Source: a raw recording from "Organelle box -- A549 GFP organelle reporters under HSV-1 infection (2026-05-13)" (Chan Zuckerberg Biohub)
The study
Live A549 human lung adenocarcinoma cells, each well carrying one of eight GFP-tagged organelle markers, are left uninfected or given mCherry-tagged herpes simplex virus 1 (HSV-1) at MOI 3, and imaged by spinning-disk confocal.

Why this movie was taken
It is one of 15 infected fields (well B5) for the ribosome marker RPL36; eight uninfected fields (well A5) are the control. It was not chosen for what it shows and may be uneventful. Four panels show one field: top left, GFP-RPL36 (maximum projection, which may not span the cells' whole depth); top right, label-free phase reconstructed from brightfield, one plane; bottom left, viral mCherry, which fills infected cells, one plane; bottom right, Hoechst (DNA), one plane. There are 8 frames, at 0, 3, 6, 9, 12, 15, 18 and 21 h after virus was added; 0.352 µm per pixel. Cells can move, divide or detach unseen between frames. Fluorescence is reduced in size and shown at gamma 0.7 with fixed contrast; the brightest parts can saturate. Bleaching, drift and focus are not corrected. Fields of one well may overlap and are not independent replicates.

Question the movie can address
Do the ribosome marker, cell appearance, viral mCherry and DNA stain change over 21 h after virus addition, and if so, when and in which cells?

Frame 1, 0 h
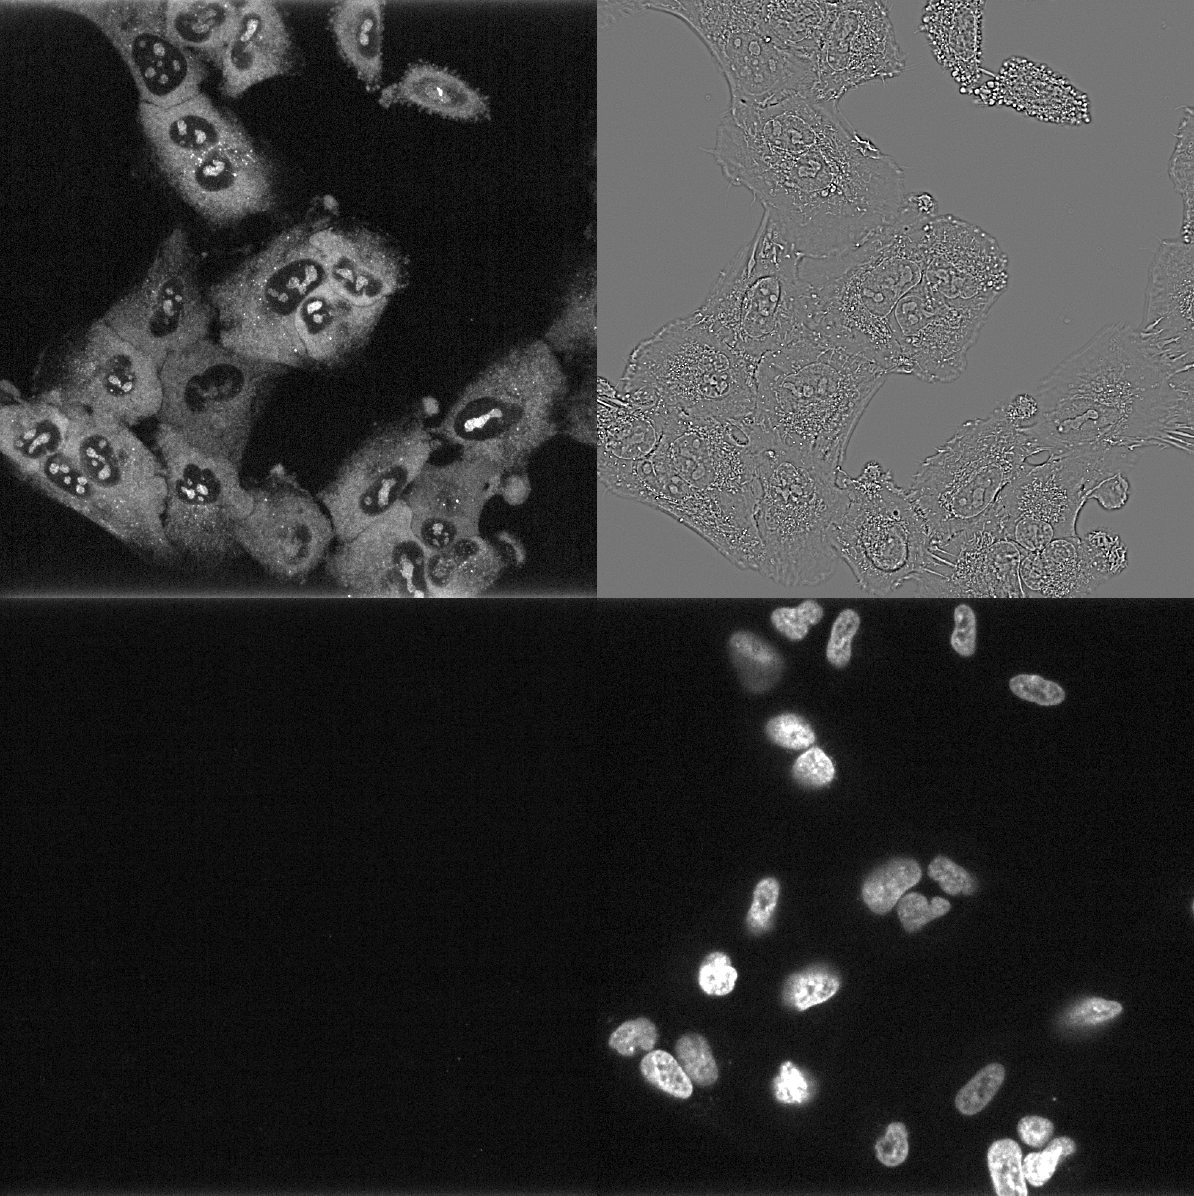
These A549 cells are making ribosomes, and GFP-RPL36 marks both ends of that process. RPL36 is a large-subunit protein: it is made in the cytoplasm, imported into the nucleus and built into pre-60S particles in the nucleolus, which are then exported for translation. The marker fits this cycle, with bright, lobed nucleoli in a dark nucleoplasm and a diffuse cytoplasmic pool, presumably mostly mature ribosomes. Nucleolar brightness differs between cells, through expression level or ribosome output, though depth in the projection may contribute.

HSV-1 will depend on these ribosomes, since it carries none. In other work, it delivers its genome to the nucleus, builds replication compartments that displace host chromatin and disturb nucleoli, and degrades many mRNAs with its vhs nuclease. The movie can show where RPL36 goes, but not how fast cells translate.

At 0 h no cell shows viral mCherry above background, as expected before viral gene expression. Most cells are spread in contacting islands, with oval or indented nuclei and textured Hoechst-stained chromatin; uneven Hoechst brightness may partly reflect the single focal plane. Two narrow cells at the island's edge already have a coarsely granular, beaded surface, and a few small rounded bodies sit beside others. This probably reflects earlier stress or poor spreading, so similar changes later cannot automatically be blamed on virus.

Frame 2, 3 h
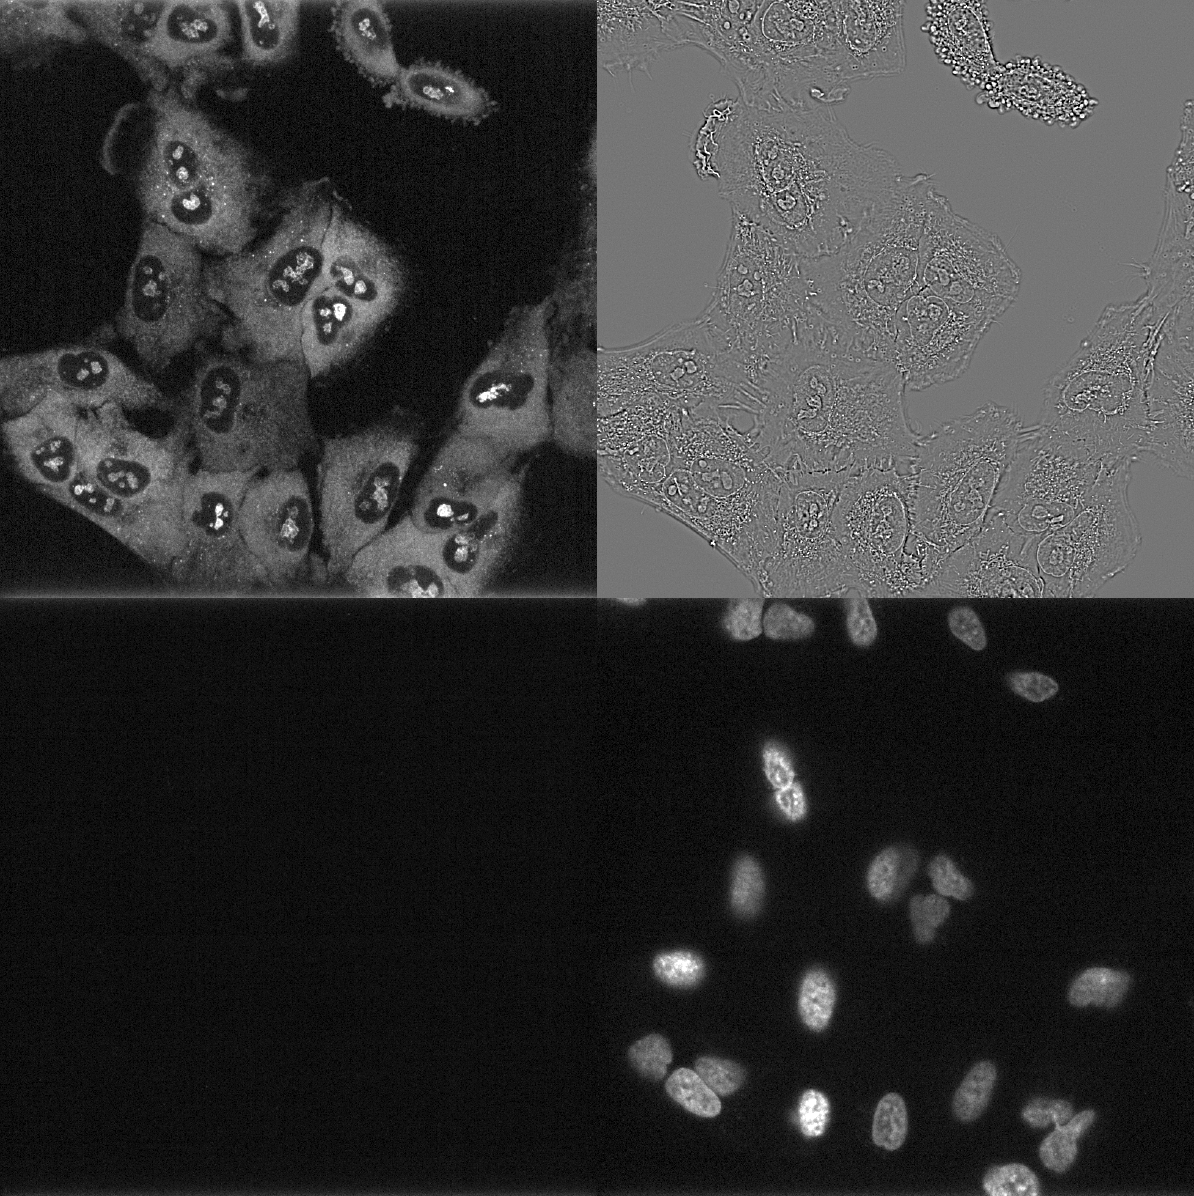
The cells are still building ribosomes and behaving like motile epithelial cells, with no sign yet that virus has taken over. Nucleolar RPL36 stays bright and lobed against a dark nucleoplasm, with the cytoplasmic pool in place, so its overall distribution is intact. Viral mCherry remains at background. In other work HSV-1 is by now expressing its first genes, but reporter accumulation and mCherry maturation lag behind, so silence here does not rule out entry.

Cells in the lower islands have shifted and flattened against each other; one that was compact, with a poorly defined nucleus, now shows a clear dark nucleoplasm. Most rounded bodies beside cells are gone, probably detached or resorbed, while the two beaded cells persist. A new granular crescent borders the binucleate cell, possibly a fragment or retracted neighbour.

That cell's paired nuclei look narrower, with brighter chromatin rims. This could be early chromatin rearrangement, but rotation or focal plane explains it equally well; the general Hoechst dimming may be focus or bleaching.

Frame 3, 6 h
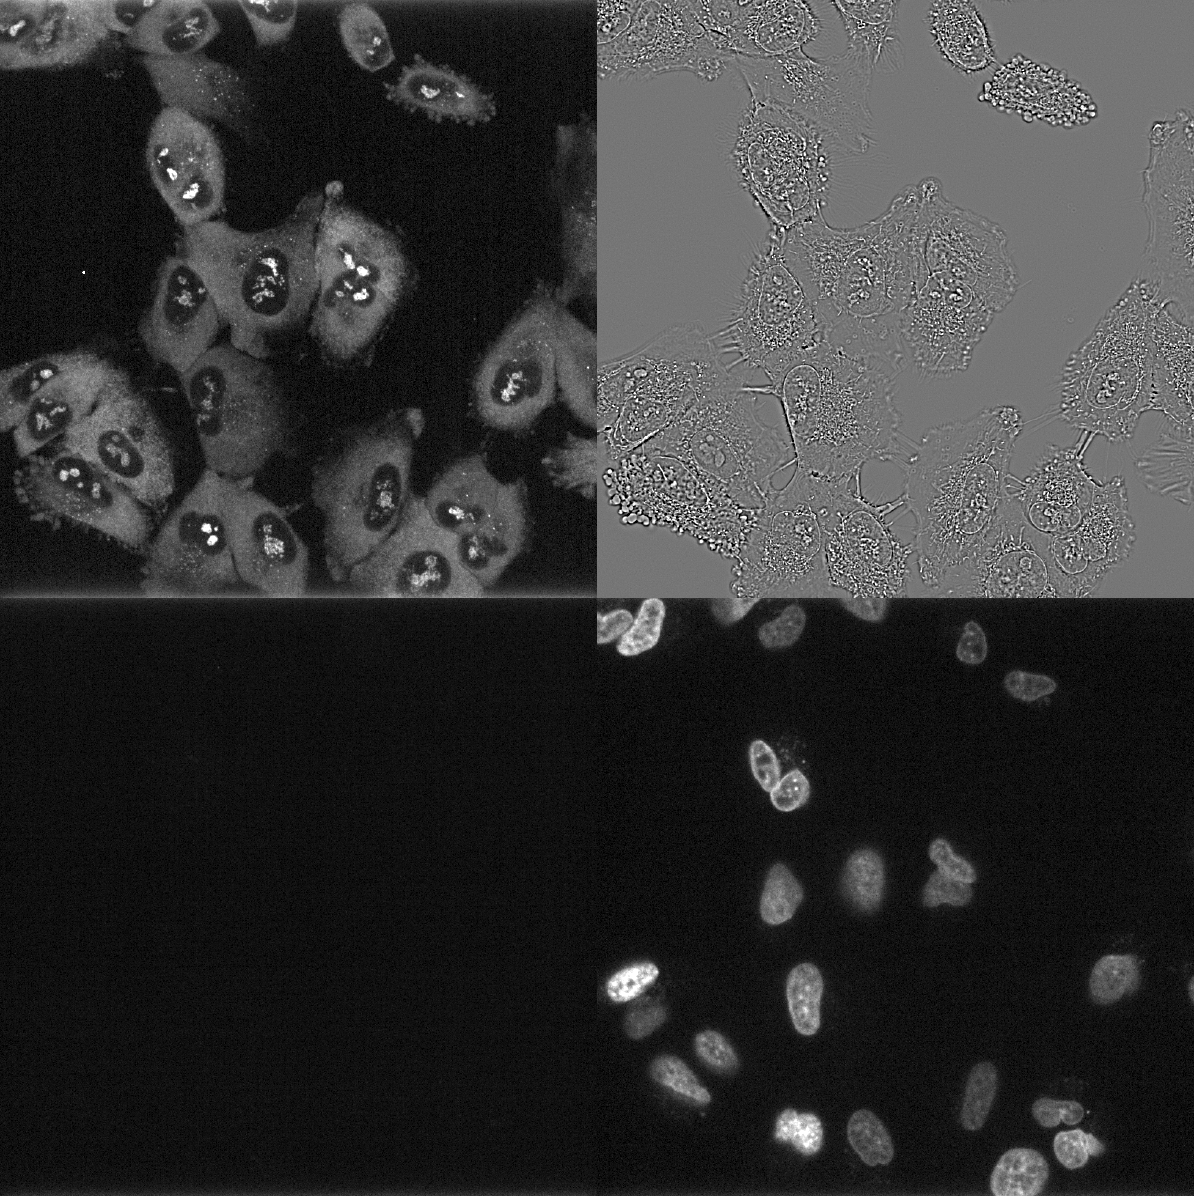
The cells are beginning to lose their spread, adherent shape, the first change here that fits infection. The binucleate cell has contracted into a compact oval with a granular surface, a lower-left cell has become coarsely beaded, and gaps spanned by taut retraction fibres have opened between neighbours. In other work HSV-1 disrupts actin and adhesion early, but the beaded cells at 0 h show that stress can look similar.

Chromatin is also reorganising in some nuclei. The binucleate cell's Hoechst now forms smooth rims with bright spots around a dimmer interior, and the central lower cell and one narrow cell show milder versions. This strengthens the 3 h suspicion of rearrangement, perhaps around growing replication compartments, though focus still contributes.

RPL36 remains nucleolar, with brighter, more compact nucleoli in several cells. The binucleate cell's greyer nucleoplasm may be cytoplasm projected over nuclei as it thickens, rather than ribosomal protein leaking from nucleoli. Viral mCherry is still at background, so infection is unconfirmed.

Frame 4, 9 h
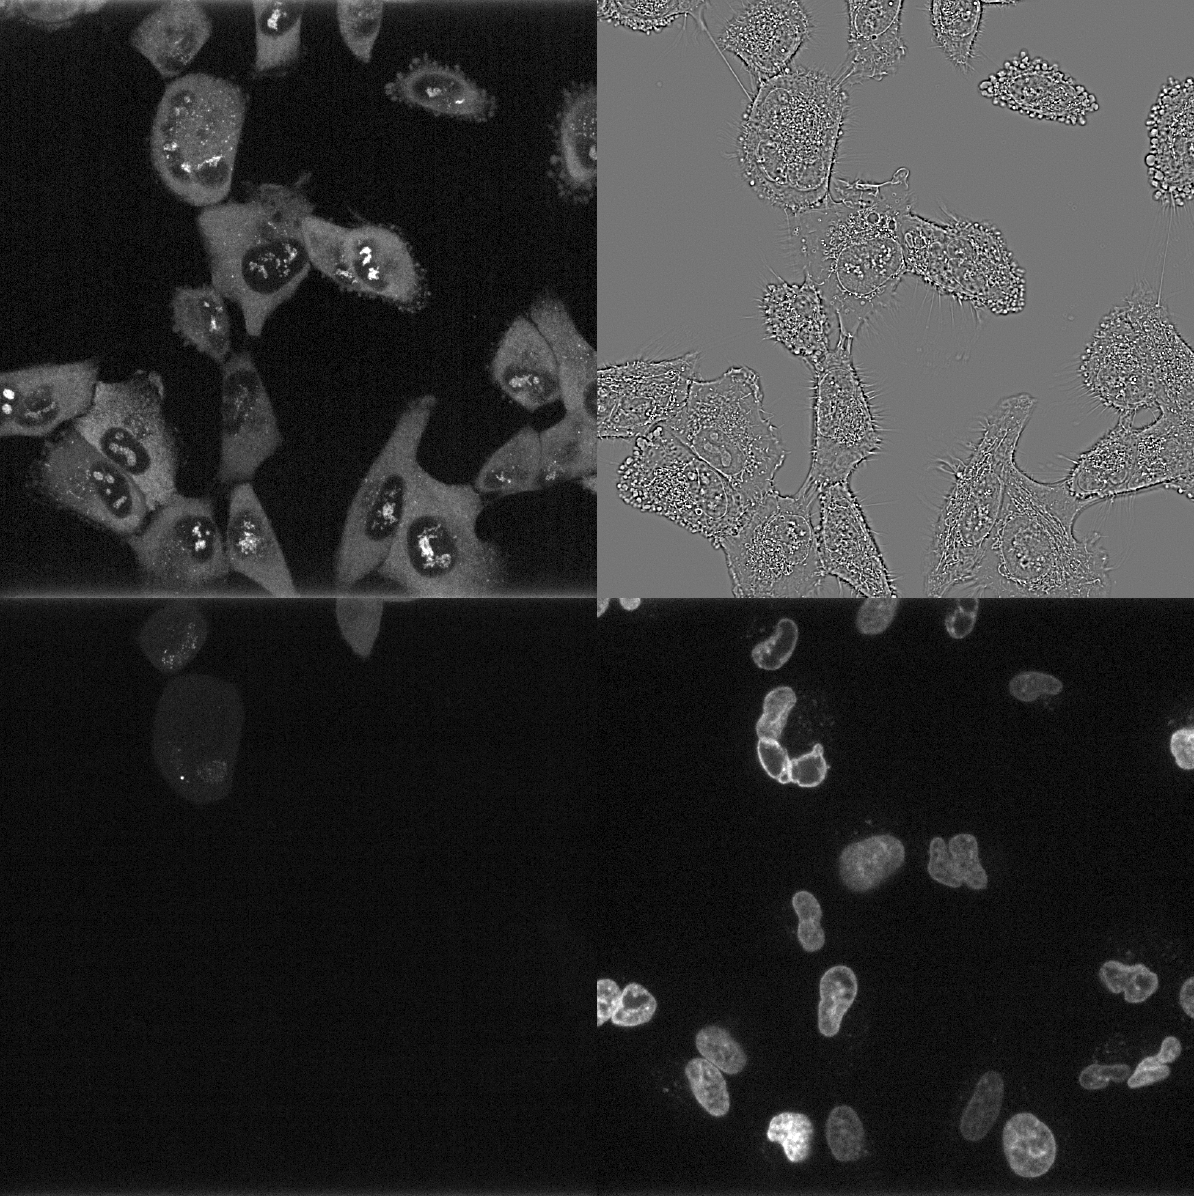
Infection is now confirmed: viral mCherry has risen clearly above background in three cells since 6 h, with at most a trace at the edge of the right-hand island. One of the three contains the binucleate cell, whose chromatin had already reorganised. Its two nuclei now have hollow interiors and bright Hoechst rims, and in one the nucleolar RPL36 is flattened toward the edge, as expected if a growing replication compartment displaces both. mCherry puncta lie inside that nucleus and the nucleus of the cell above, possibly capsid assembly sites if the tag is on a capsid protein.

A third nucleus now lies within the binucleate cell's enlarged outline. HSV-1 glycoproteins can fuse cells, but a neighbour overlapping it is not excluded.

The third positive cell is probably one of the originally beaded pair; the other remains negative, so beading alone does not identify infection. Chromatin is a better guide: cells at the left edge, in the central column and in the right-hand island are still at or barely above mCherry background, yet already show bright Hoechst rims and cleared interiors, and in the last two RPL36 has dimmed or fragmented. Remodelling therefore probably starts before the reporter is detectable. Most other negative cells keep nucleolar RPL36. Many have also narrowed or contracted, whereas uninfected fields keep spreading over this interval, which favours unseen infection over handling stress.

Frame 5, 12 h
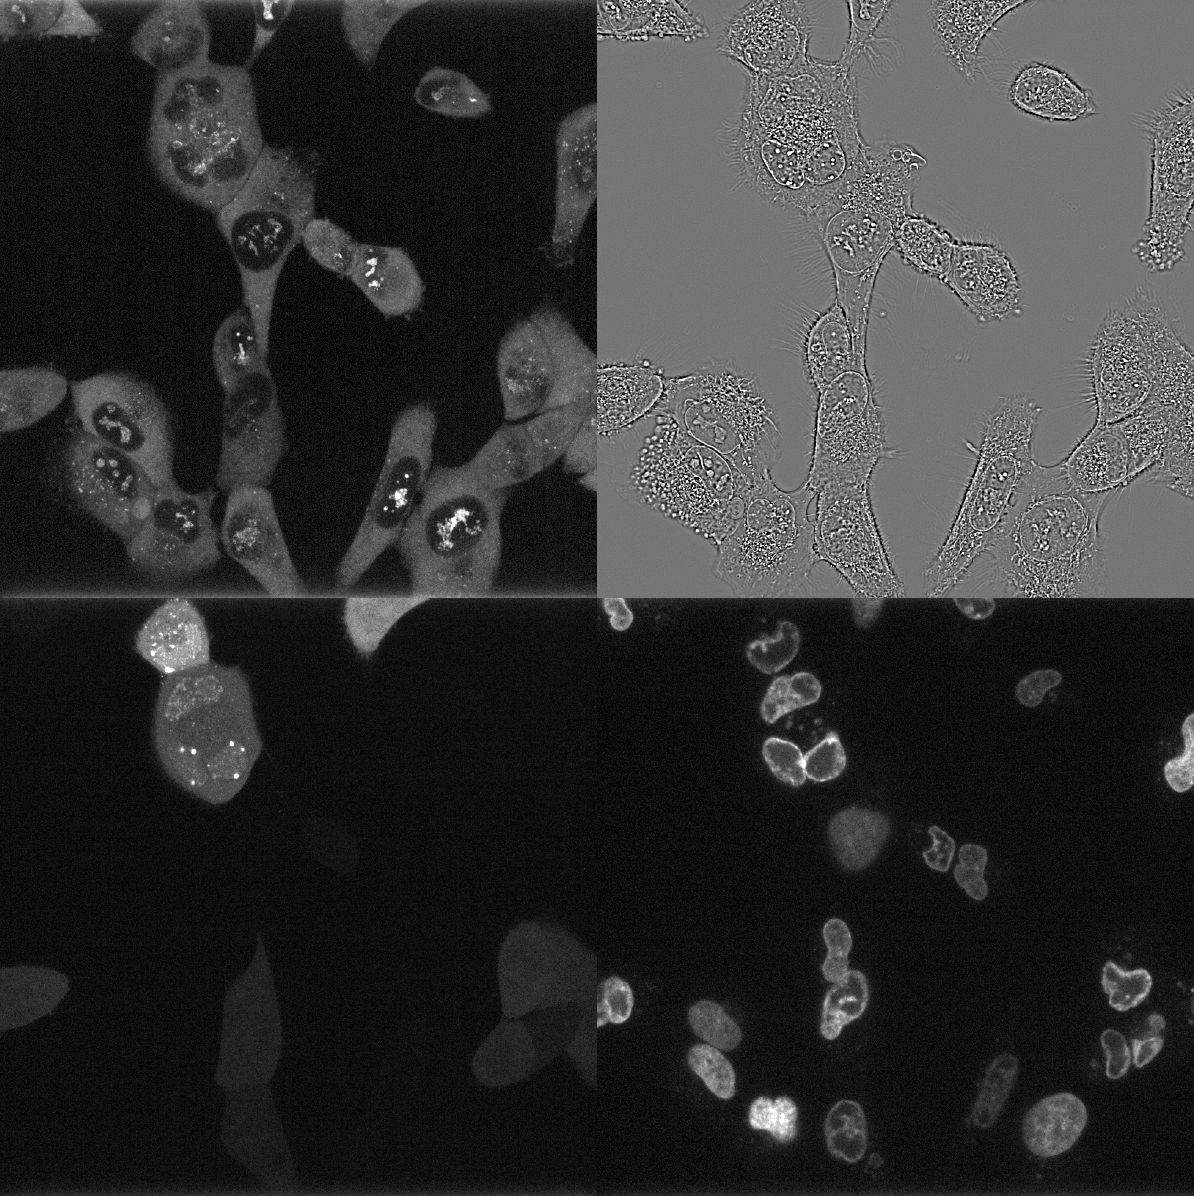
Infection has moved from three cells to a second, later group, and RPL36 now largely separates infected cells from the rest. Viral mCherry has brightened in the early cells and appears faintly in the left-edge cell, two central lower cells, the right-hand island and one of two cells that overlapped at 9 h and now meet only at a narrow waist, with mCherry stopping sharply at their boundary. These nuclei mostly have bright chromatin rims around hollow interiors, while nucleolar RPL36 is thinned, scattered or nearly lost, most clearly in the right-hand island. Well-preserved nucleoli are mostly in cells with no mCherry or only a trace. This probably reflects replication compartments displacing nucleoli and reduced ribosome assembly, but the marker cannot distinguish less synthesis from dispersal. In other work HSV-1 redistributes the main nucleolar proteins (PMC13757682).

In the trinucleate cell, mCherry fills one continuous cytoplasm and puncta now occupy the third nucleus, favouring fusion over overlap. Its other nuclei show fewer, larger foci, possibly coalesced assembly sites.

Several beaded cells have smoothed, so surface beading is reversible and a weak sign of infection. Contraction is different: the cells still cover much less of the dish than at 3 h, while uninfected fields go on filling in, so the loss of spreading does fit infection.

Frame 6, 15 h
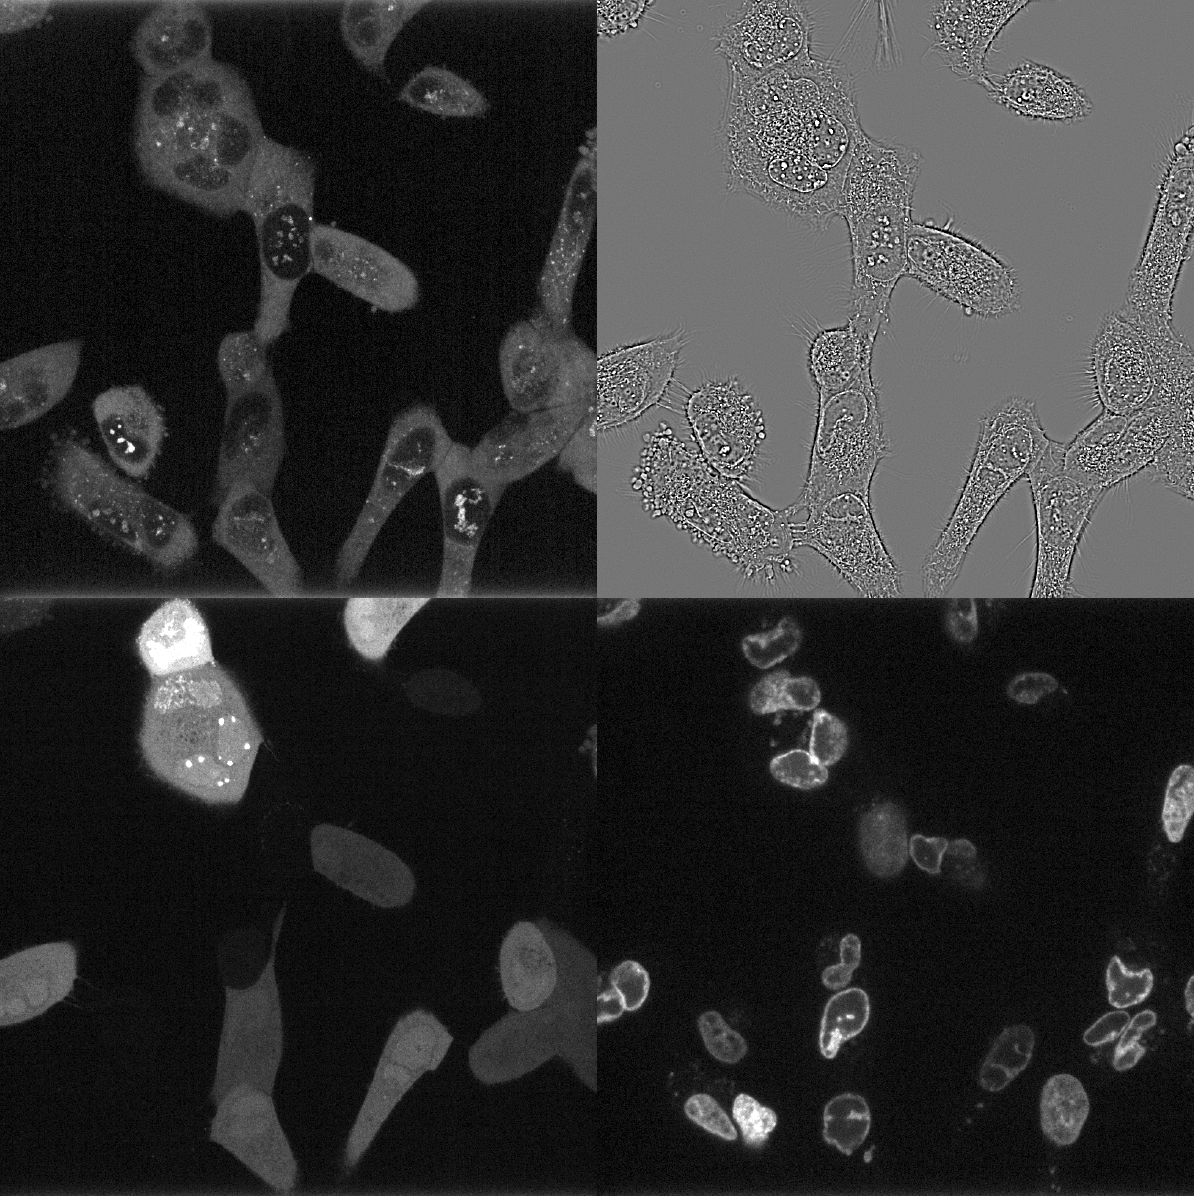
Infection is spreading across more of the field, and nucleoli fail as each cell turns on. The narrow lower cell, which at 12 h had only a trace of mCherry and bright nucleoli, is now strongly positive. Its RPL36 has thinned to an arc at the nuclear edge and its chromatin is partitioned. In the lowest central cell, chromatin and remaining RPL36 form a matching bar across the nucleus, as if squeezed between two expanding replication compartments. The remaining beaded cell at upper right and the small upper cell of the central column have also become faintly positive.

The pair beside the spindle-shaped cell now shares one smooth outline, with two adjacent nuclei and equal mCherry on both sides. At 12 h the reporter stopped sharply between them, so their cytoplasms have probably joined by cell fusion, perhaps through viral glycoproteins. The previously negative partner has lost its bright nucleoli.

mCherry has also intensified beside and within the nucleus of the topmost cell, consistent with late viral protein accumulation. Faint puncta trace the nuclear rim of the still-negative spindle-shaped cell, possibly incoming capsids. The contracted lower-left cell and lower-right cell remain negative and keep bright nucleoli.

